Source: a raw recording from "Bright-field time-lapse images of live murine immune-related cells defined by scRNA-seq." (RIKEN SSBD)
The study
The depositors filmed single live mouse cells, then isolated each with an automated cell picker and profiled it by single-cell RNA sequencing, which gave its type. One set covers three cell lines (T cell, leukemia, hematopoietic progenitor); the other covers primary blood CD4+ T, CD8+ T and B cells.

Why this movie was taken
It is one of many recordings in a collection linking the label-free appearance of single cells to sequencing-defined type; it was not chosen for an event. This cell was typed as the leukemia line; the lines were apparently imaged as a mixture (inferred from the file name). Greyscale bright field, one focal plane, Nikon Ti2-E, 20x objective; brightness is optical contrast that depends on focus, not a reporter. Single panel, 30 frames, 1 min apart, 0 to 29 min. The crop is 32 x 32 µm, enlarged 4x to 0.08 µm per pixel, with fixed contrast and no frames dropped or averaged. It appears re-centred on the cell in each frame, so travel cannot be measured and debris may shift. No treatment, stimulus or control is recorded; medium, temperature and substrate are unknown.

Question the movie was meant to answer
No specific question is recorded for this movie; what do the outline, surface and visible interior of this cell look like over 29 minutes, and do they change?

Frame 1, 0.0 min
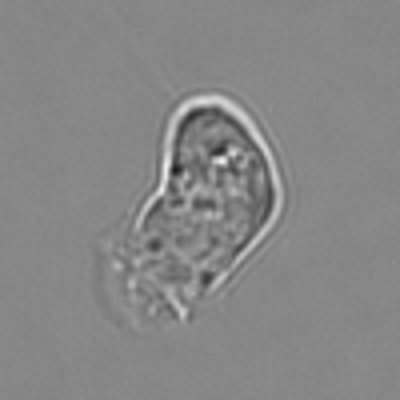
This is a single mouse leukemia-line cell, a blood-lineage cell with its membrane backed by an actin-myosin cortex. In such cells, cortical tension tends to round the body, while local actin assembly can push out thin lamellae and myosin contraction retracts them. The recording asks how much outline, surface and interior change over half an hour without any recorded stimulus. The cell is unlabelled, so contrast comes from refractive index, thickness and focus.

The cell is already polarised rather than round, roughly 19 µm long and 9–10 µm wide. Its thick body bends light strongly at a smooth, steep edge, whereas the opposite end loses that rim and thins into a ragged sheet with a faint curved border, probably a lamella spread on the substrate. Faint streaks run outward from the thick end, as retraction fibres would, hinting that this end is the rear and the sheet the front, although one frame cannot show travel. A shallow indentation on one flank separates the body from the spreading end, possibly a cortical constriction. Refractile granules, perhaps vesicles, lysosomes or lipid droplets, crowd the thick half, and a few dark bodies lie near the thin end. No nucleus can be outlined confidently. The continuous edge and textured interior give no clear sign of lysis.

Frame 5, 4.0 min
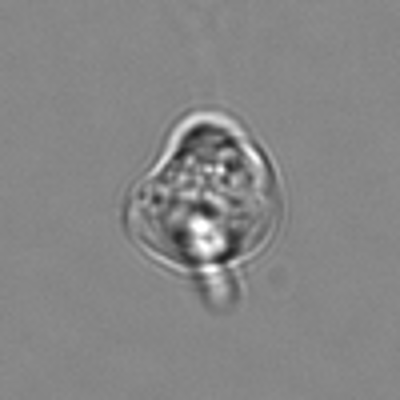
The cell crawls about 18 µm toward its spread end while it pulls in, rounds up and spreads again, so contraction and protrusion are carrying it forward. The faint texture around the cell, taken as fixed, gives this travel: about 10 µm of it falls between 1 and 2 min, when rear and front margins advance together, and the cell nearly stops by 4 min. By 1 min the ragged sheet has narrowed and the thick end has squeezed into a short neck. By 2 min the body is a compact oval, about 12 by 10 µm, with its granules crowded into a strongly refracting interior, probably because actomyosin tension made the cell thicker.

A bulge then swells at the formerly thin end, and by 4 min thin, smooth-edged lamellae flank both sides, widening the cell to about 13 µm. A blunt, blurred projection about 4 µm long extends between them, probably a pseudopod or bleb lifted out of the focal plane. The intense brightness at its base likely reflects thick, curved cytoplasm acting as a lens, though focus contributes.

Protrusion returns to the same end, so polarity survives the rounding. The smooth, thick pole trails, with faint streaks stretching behind it; it is therefore the rear, probably a uropod leaving retraction fibres.

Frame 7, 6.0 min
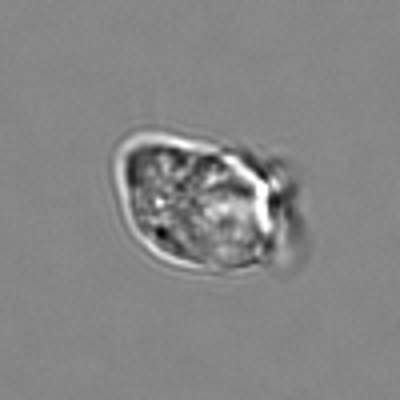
The cell turns by moving its active end around its flank: the protrusive pole swings about 70–90° in two minutes, while the smooth, thick pole stays roughly opposite. Protrusion and contraction are probably redistributing unevenly around the cortex. By 5 min one flanking lamella has gone, leaving a steep edge, while the other side stays thin. The single blunt projection gives way to forked folds, and by 6 min to a ragged, partly defocused flap beyond an intensely refracting border. This irregular, folded form favours actin-driven ruffles or a lifted pseudopod over a simple bleb.

The body tightens into a tapered oval about 12–13 µm long. Dark granules from one flank appear to shift with the turn, suggesting that the body pivots with its cortex, although individual granules cannot be followed securely at this interval.

The faint streaks keep their direction and, against the fixed background, their place to within about 1 µm, while the cell shifts about 5 µm sideways. This supports substrate-bound retraction fibres and the thick pole as the rear, and it makes this a turn in place rather than a run.

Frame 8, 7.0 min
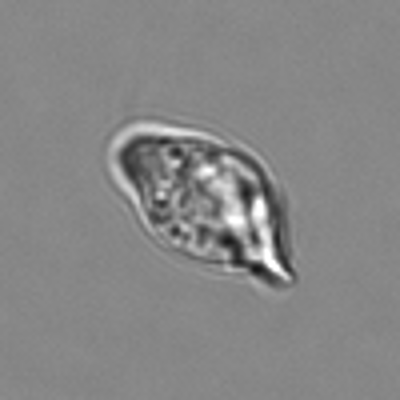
The cell collapses its protrusion within a minute, changing from a blunt oval with a ragged flap to a teardrop about 18 µm long and 10 µm wide, while its rear stays put. The folded flap is gone, and that end now narrows to a single point, with strongly refracting ridges converging on it. Contraction probably gathered the flap into this spike, perhaps around a remaining adhesion, although a newly folded protrusion could look similar.

At the opposite pole, the smooth end now stands out as a rounded cap about 2–3 µm deep. Its interior is nearly free of granules, and one flank curves inward just behind it. The cap is not a new protrusion: its outer margin moves less than about 1 µm against the fixed background, and streaks still end beside it. The flanks have probably drawn in behind an anchored pole, giving it the form of a uropod, the contractile rear of migrating leukocytes.

The teardrop shape could suggest that the tapered end is the rear, but the streaks and the cell's earlier run both point the other way. Polarity has therefore probably not reversed; the cell barely moves as its front fails to hold.

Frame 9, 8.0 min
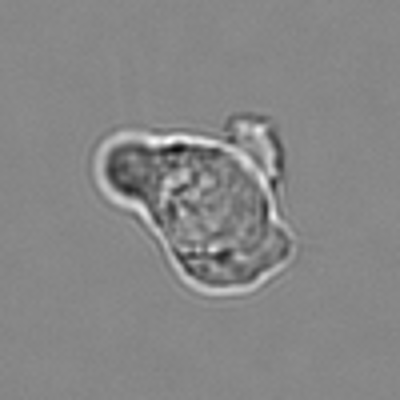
The cell releases its tapered, strongly contracted shape and relaxes into a broader, flatter body, while its organelle-poor cap becomes more sharply set off. The cap is now a rounded lobe about 5 µm wide behind a concave neck. Its outer margin has not advanced against the fixed background, so the neck has probably formed by the flank drawing inward rather than by the cap growing. Few granules enter it. With the faint streaks still just beside it, this pole fits an anchored rear resembling a uropod.

At the opposite end the point and converging ridges vanish, replaced by a broad, blunt margin. Local myosin tension has probably eased or an adhesion has let go, supporting that taper as a collapsed protrusion. A crumpled flap, roughly 3 by 5 µm, now lies outside the flank; it may be a lifted ruffle or the displaced spike, but its origin fell between frames.

With the strong lensing gone, partly perhaps from focus, a rounded region about 8 µm across becomes visible, probably the nucleus, with granules along its borders.

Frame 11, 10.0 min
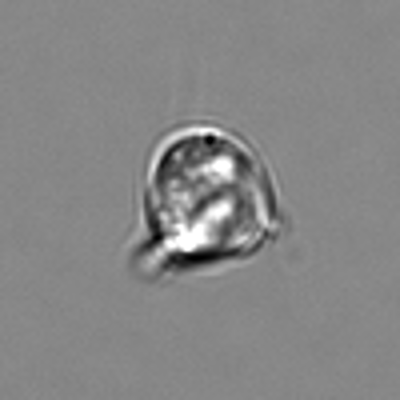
The cell stretches out and then snaps back into a compact dome, repeating its cycle of spreading and contraction without leaving its place. At 9 min it is about 19 µm long. The cap has broadened into a smooth, blunt pole, while a granule-filled arm about 7 µm wide extends the opposite way, where the crumpled flap had been. The arm's beaded, rimless margin suggests thin cytoplasm held by adhesions, and its position supports the flap being part of the cell.

By 10 min the arm is gone and the body measures about 11 by 12 µm. The arm's side draws in by about 7 µm, shifting the cell's centre about as far. Contraction probably pulled the arm in after its adhesions failed, perhaps leaving the small tuft on one flank. Thickened cytoplasm lenses strongly again, hiding the probable nucleus. A blurred projection about 3 µm long now juts from the former cap's side, possibly a lifted pseudopod or bleb.

The arm looks more like a failed front than a rear. The substrate-bound streaks still end at the dome's smooth margin, and a dark body beside that margin stays within about 2 µm of its place, as expected if the cell recoiled onto an anchored rear.

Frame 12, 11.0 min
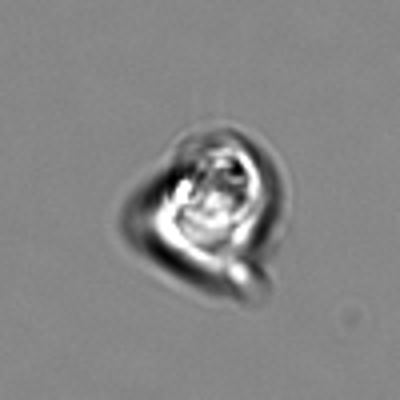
The cell begins pushing out again within a minute of compacting, so contraction and renewed protrusion follow each other without a lasting round phase. It widens to about 13 by 15 µm. A broad, smooth lobe with few granules now occupies the former cap's side, where only a narrow projection stood, and its margin lies about 2–3 µm farther out. That projection probably widened as pressure or actin assembly drove cytoplasm into it, although collapse and replacement would look similar at this interval. A separate stubby knob, about 3 µm long, juts from the side of the lost arm; it could be a remnant of that arm or a new bleb.

A strongly refracting border now encloses much of the granular interior, suggesting a tall body above thinner margins, though a focus change could contribute.

The cell's centre moves less than 2 µm, so this is reshaping rather than travel. The faint streaks keep their place on the substrate and still end at the opposite margin, which supports retraction fibres at an anchored rear. The faint outside spot moves about 6 µm on its own, so it is loose debris and cannot report the cell's direction.

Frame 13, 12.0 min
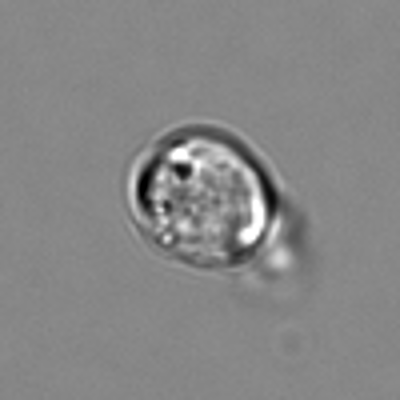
The cell withdraws its broad lobe and rounds into a nearly circular body about 12 µm across, so the lobe did not become a lasting front. Cortical contraction probably pulled that cytoplasm back within the minute: the margin retreats about 4 µm, leaving it smooth and continuous where the lobe had been. Protrusion persists only on the side of the stubby knob, where a blurred, folded projection now reaches about 3–4 µm out and is wider than the knob was. The knob may have grown into a ruffle or pseudopod lifted out of focus, which makes a passive remnant of the old arm less likely, though replacement by a new protrusion is possible.

The intense central lensing fades, exposing a finely granular interior with a dark body about 1.5 µm wide near one edge, perhaps a vacuole or droplet. It lies within about 2 µm of where a dark body has sat on the substrate since 9 min, so it is probably the same one, held near the anchored rear. The body may have flattened, but focus could contribute.

The cell's centre shifts about 5 µm back toward the folded projection as the lobe empties. The faint outside spot stays within about 1–2 µm of its place this minute, so its apparent jump is mostly the cell's own shift.

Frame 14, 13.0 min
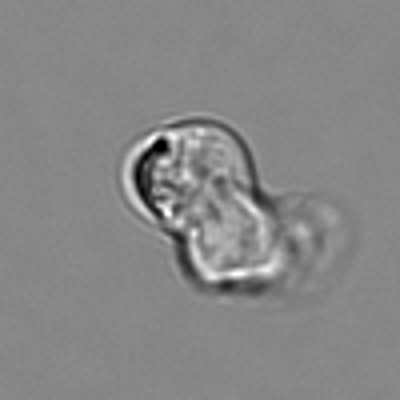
The cell breaks out of its rounded state within a minute by pushing a large lobe out beside the ruffled side, so the near-circular shape was only a pause. It is now about 16 µm long. A waist roughly 7–8 µm wide, indented on both flanks, separates the old round body from a squarish lobe about 6 µm long. Cortical tension probably squeezes cytoplasm through this waist into a weakened or actin-pushed region. The waist resembles a cleavage furrow, but its sudden appearance and the lobe's likeness to earlier protrusions make division unlikely.

Granules and dark bodies remain mostly in the opposite pole, while the lobe's interior is smoother. It may be organelle-poor cytoplasm, or part of the nucleus may have entered; no nuclear border settles this.

The blurred projection persists and now fans out about 6 µm with a faint curved border. Its growth supports active protrusion, probably a thin sheet or pseudopod above or below focus. The protrusive side has therefore outlasted the rounding. The granule-rich pole has not moved from its place on the substrate, so the lobe and fan extend from an anchored rear and the cell has not yet begun to travel.

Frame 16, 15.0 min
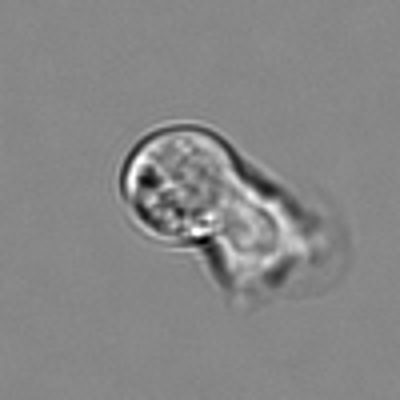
The cell keeps a two-part shape for the first time: a round, granule-packed body and a smoother lobe stay joined by a waist about 6 µm wide for three consecutive frames. Sustained cortical tension probably holds the body round while cytoplasm is pushed toward the lobe. The waist does not narrow progressively and no second nucleus appears, so division remains unlikely.

By 14 min the lobe has swung roughly 30° toward the fanned projection's site, and the fan is no longer visible. The lobe may have filled or absorbed it, though a focus shift could hide a thin sheet. By 15 min the body has tightened to about 9 µm across, and the lobe's closed end has broken into ragged folds with a faint, curved border beyond. This suggests renewed ruffling, probably actin-driven, at the same pole.

Large granules stay in the body, whereas the lobe now contains an oval outline about 4–5 µm across. It could be part of the nucleus squeezed through the waist, or merely a membrane fold.

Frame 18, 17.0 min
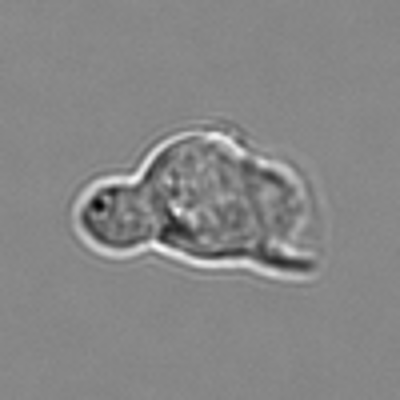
The cell leaves its anchored spot by drawing its round body forward into the lobe, behaving like an amoeboid cell that squeezes its contents through a constriction. At 16 min the lobe has swollen to about 10 µm long and contains granular cytoplasm. The round body bulges a smooth, granule-free cap about 2 µm deep, probably a bleb under cortical pressure. By 17 min that cap is gone and the place on the substrate where the round body sat is empty: the cell's trailing margin has advanced about 6 µm in a minute and its centre about 7 µm. A knob only about 5 µm across trails a main body about 9 µm wide, while the far end carries a thin lobe, a faint outer border and a stiff-looking ridge about 4 µm long, perhaps a folded lamella edge.

The knob lies at the rear of this movement, so if it is the emptied round body, contraction has made it a tail resembling a uropod. Its dark body lies within about 1 µm of where one sat just inside the lobe at 16 min, however, so the granules in the knob may come from the lobe rather than the old body.

A line crossing the 5–6 µm waist at 16 min could be a cortical fold or a boundary between two touching cells. The waist still does not narrow steadily, giving little support for division.

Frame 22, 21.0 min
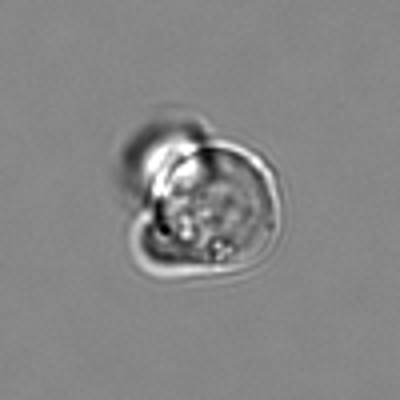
The cell runs about 15 µm in three minutes toward its spreading side, then stalls as that front splits and collapses. The knob stays at the trailing end throughout with a dark body beside it, probably the same granule, and its margin advances about 17 µm by 20 min. It is therefore the rear, probably a contractile uropod following the front. By 18 min the opposite end fans into an angular front about 13 µm wide with a thin sheet beyond. By 19 min the waist has opened into a smooth lemon-shaped cell, so the line at 16 min was probably a cortical fold, and division or two touching cells is now unlikely.

At 20 min the front splits into a forked ruffle and a granule-containing lobe, perhaps competing sites of actin assembly. Within another minute both are gone and the body rounds to about 12 µm, probably through actomyosin contraction or lost adhesion. The rear holds its place while the cell's centre slips back about 3 µm.

A strongly lensing, defocused projection now swells beside the knob, not at the former front. It may be a bleb or lifted pseudopod, so protrusion can return close to the rear; its origin fell between frames.

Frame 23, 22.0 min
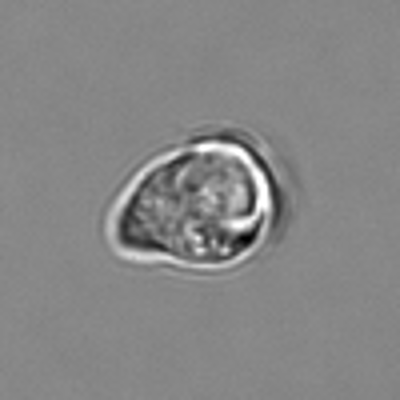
The cell takes in the defocused projection and becomes a smooth teardrop about 13 by 10 µm, so this protrusion lasts no more than a minute or two. As the projection disappears, the neighbouring knob merges into a broad, blunt taper filled with fine granules. Cytoplasm has probably flowed back from the projection into this end under cortical tension, although the projection could also have dropped into focus and become part of it. The knob's neck and nearby dark body are no longer distinct, but the cell's centre moves about 3 µm away from this taper, so it still acts as the rear.

The opposite pole now holds a finely textured, rounded region about 6–7 µm across, with the large refractile granules still gathered along the flank beside it. This could be the nucleus pressed against the cortex. However, its strongly refracting border runs on from the cell margin and hooks inward, favouring a membrane fold or overlapping lobe there. The adjoining dark wedge probably reflects that steep relief rather than a new organelle.

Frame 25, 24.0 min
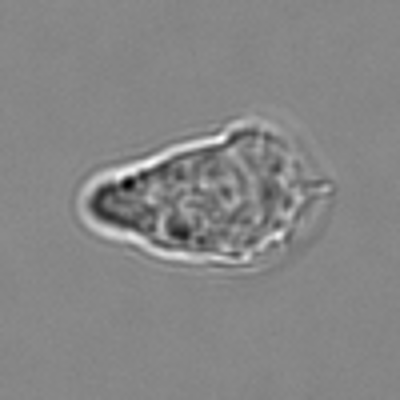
The cell throws out a large pseudopod and then spreads into a flat, elongated shape as it resumes its advance, so protrusion returns to the broad pole opposite the taper. At 23 min a blurred arm about 7 µm long rises from the shoulder of that pole, probably lifted above the substrate. By 24 min the arm is gone and this end is a ragged, rimless front with a faint curved border beyond, suggesting a thin lamella, and a ridge or spike about 2–3 µm long. The arm may have settled and spread, or retracted while a new front formed.

Over these two minutes the front margin gains about 9 µm and the rear about 4 µm, so the cell lengthens to about 18 µm because its front outruns its rear. The opposite pole keeps its smooth, steep edge, and a dark body lies beside it in both frames. Trailing behind the advance, it fits a persistent, contractile rear.

The strongly refracting hooked border is lost, and no nuclear outline remains, favouring a transient fold or lobe over the nucleus. Fading lensing fits flattening, though focus may contribute.

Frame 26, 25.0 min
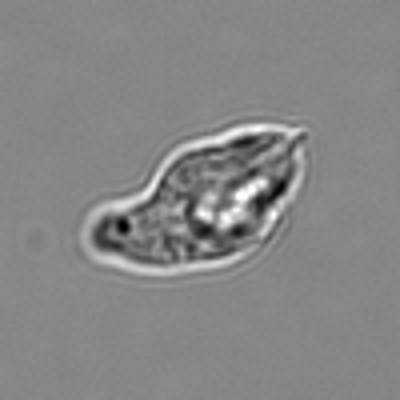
The cell draws its rear up behind its front and gathers the ragged front into a smooth, closed outline, so the spread lamella lasts only about a minute. The rear margin advances about 6 µm and the cell's centre about 7 µm, probably through rear contraction while the front adhered. The thin, rimless margin and faint border beyond it are gone, and a steep rim now encloses the whole cell, which stays about 19 µm long but narrows to about 8–9 µm across. The front end swings roughly 20–25° and tapers to a point, from which a straight ridge runs back over the body. The lamella probably folded back or was drawn in by contraction, with the former spike perhaps becoming this ridge, although one-minute sampling hides the step.

Intense lensing returns behind the front, suggesting that cytoplasm has piled up or membrane has folded there, though focus may contribute.

The opposite pole keeps its blunt shape and nearby dark body, now with a concave flank just ahead of it. It trails the movement, which supports a persistent contractile rear resembling a uropod.

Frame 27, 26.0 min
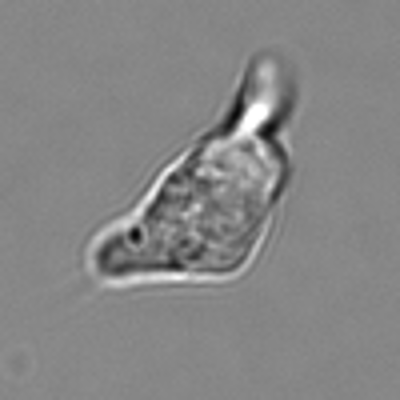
The cell throws out another large pseudopod from its front as it advances about 7 µm, repeating the 23 min event at the same pole. A blurred arm about 6–7 µm long and 4 µm wide now rises beyond the body, bent away from the previous long axis, and the pointed tip and ridge are gone. Its defocus and brilliantly refracting base suggest thick cytoplasm lifted off the substrate. Pressure-driven flow into a weakened cortex or actin assembly could both fill it this fast; in other cells, blebs are driven by such pressure [PMC3989058].

The lensing mass behind the front disappears, leaving an evenly granular body. Piled-up cytoplasm may have fed the arm, though a focus change could also hide it.

The blunt pole keeps its shape and dark body while the body moves on: the dark body itself travels about 6 µm toward the arm's side. Faint streaks now trail directly from this pole, as expected of retraction fibres drawn out by a rear that has just moved, which strengthens the uropod-like reading. A faint outside spot also shifts, partly by its own movement of 5–6 µm, so it is loose and a poor marker of travel.

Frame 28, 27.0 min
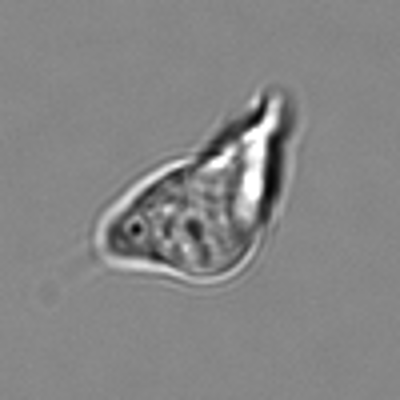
The cell draws its pseudopod back into the body within a minute, while the opposite pole holds its place and the advance stops. The blunt arm has shrunk to a tip about 2 µm wide on a broad cone, and the whole cell shortens from about 23 to 19 µm, with its centre slipping back about 2 µm. Strongly refracting ridges converge on the tip, one running nearly 10 µm down the flank. Cortical contraction has probably folded excess membrane and pushed cytoplasm back into a thick shoulder, though the arm could also be tilting through focus. The similar ridges at 7 min, also at the end away from the streaks, probably marked a collapsing protrusion too.

The rear narrows but keeps its dark body and trailing streaks, supporting a persistent pole. Larger dark bodies now show mid-cell, perhaps vacuoles or droplets brought into focus or displaced by the inflow.

The faint outside spot moves about 4 µm closer to the rear while the rear itself shifts little. The spot is therefore moving, either drifting or being drawn in by the streaks.

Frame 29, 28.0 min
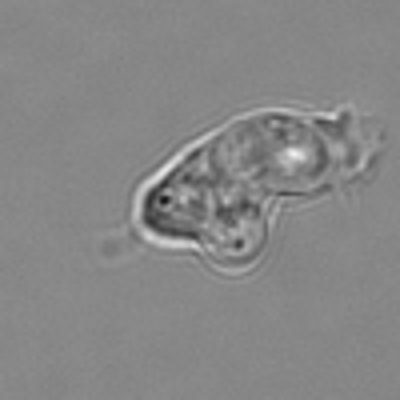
The cell spreads its front back out and also bulges sideways, while the rear holds its shape and place. The collapsing cone and its ridges are replaced by a broad, flatter body about 21 µm long, ending in a ragged, rimless fringe 4–5 µm deep with small spikes, probably actin-driven ruffling. This is the second time at this pole that a lifted arm has been followed by a low spread sheet, as at 23–24 min, this time after a visible withdrawal.

On one flank a smooth, rounded lobe about 5–6 µm wide appears between two indentations. It resembles a bleb, but it holds dark granules, so cytoplasm has probably been pushed into a locally weak cortex.

With the lensing gone, an oval region about 9 by 6 µm with curved borders shows behind the fringe; it could be the nucleus lying forward, or an overlapping lobe.

The rear keeps its dark granule and moves less than about 1 µm, so the new fringe is not yet carrying the body forward. The outside spot draws about 3 µm closer along the shortening streaks. With the rear stationary, this favours a tether being reeled in over fixed debris, although drift remains possible.

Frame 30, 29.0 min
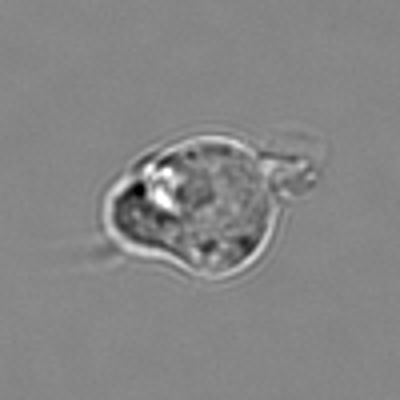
The cell pulls most of its spread front back into a broad body within a minute, ending the recording in another contraction phase. The total length falls from about 21 to 17 µm. The front's ragged fringe is reduced to a crumpled tuft about 4–5 µm long with a straight edge and a faint border beyond it, probably folded membrane still held out by actin or an adhesion. The side lobe no longer stands apart. Its neck has opened into a smooth bulge with dark granules along its margin, as expected if cytoplasm flowed back and pressure evened out.

The oval region behind the fringe is gone, favouring an overlapping lobe over the nucleus. Intense lensing now sits beside the rear's dark body, with a thin flap on the adjacent flank, suggesting that contraction folded the cortex there.

The blunt rear has stayed in place since 26 min, and its streaks now reach about 5 µm. The outside spot is no longer separate, but a dark thickening lies where the streaks meet the rear, possibly the spot now drawn in, which would fit a reeled-in tether. Over 29 minutes, the cell keeps remodelling without dividing or visibly lysing, and it ends about 44 µm from where it began.

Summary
This leukemia-line cell crawls like an amoeboid cell, repeatedly pushing out lobes and thin sheets and pulling them back within a minute or two, probably through local actin assembly, cytoplasmic pressure and actomyosin contraction. Against the faint background texture, taken as fixed, it ends about 44 µm from its start. It runs about 18 µm toward its ragged front (0–3 min), with a smooth, streak-bearing pole trailing. It then stays within several µm (4–16 min) while protrusions swing around the flank (5–6 min), collapse to a point (7 min), stretch into an arm (9 min), retract into a dome (10 min), and re-form as a lobe (11 min). It is nearly circular at 12 min. From 13 to 16 min a waist separates a round, granule-rich body from a growing lobe; by 17 min the body has been drawn forward, leaving a small trailing knob. The waist opens by 19 min, so division is unlikely. The cell runs about 41 µm in a new direction (16–26 min), knob last, with a brief recoil at 21 min, then stalls (26–29 min) while its front withdraws, spreads and withdraws again.

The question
The movie answers this partly. The outline clearly changes: a ragged-ended oval at 0 min, a compact dome at 10, a two-part shape at 15, a closed, elongated form at 25 and a broad body with a crumpled tuft at 29. The surface alternates between smooth, steep margins and ruffles, lobes and thin sheets. The interior is granular throughout, with dark bodies and shifting, strongly refracting regions, but focus and thickness also alter this contrast, so organelle rearrangement is uncertain. No nucleus is identified reliably, and no division or clear lysis is seen. Another recording of this line also shows crawling with a trailing knob, while a T-line cell stayed round and nearly in place, but so few cells cannot show what is typical.

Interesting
1. The front twice goes from a lifted arm to a low sheet: directly at 23–24 min, and after a withdrawal at 26–28 min. Pressure-driven and actin-driven protrusion may alternate. I am confident of the shapes but not of the mechanism. Faster three-dimensional imaging with F-actin and membrane reporters, plus Arp2/3 or myosin inhibition, would test this.

2. A smooth, steep-edged pole trails both runs, with streaks fixed to the substrate at 5–11 min and new streaks at 26–29 min, and usually a dark body beside it from 9 min. It is probably a uropod with retraction fibres. The dark body could be lysosomal, since lysosomes gather at the uropod in migrating dendritic cells [PMC8184920]. My confidence is high that this pole is the rear, moderate that it is a uropod and low for the organelle. Myosin and ERM-protein reporters, a lysosomal dye and adhesion imaging would test it.

3. The round body seems to empty through a 5–6 µm waist (13–17 min) while large granules initially stay behind, and this begins the second run. The constriction may sort organelles, or the nucleus may occupy the lobe. Confidence is high for the forward shift, moderate for transfer and low for sorting. Nuclear and lysosomal dyes with volumetric imaging would tell.

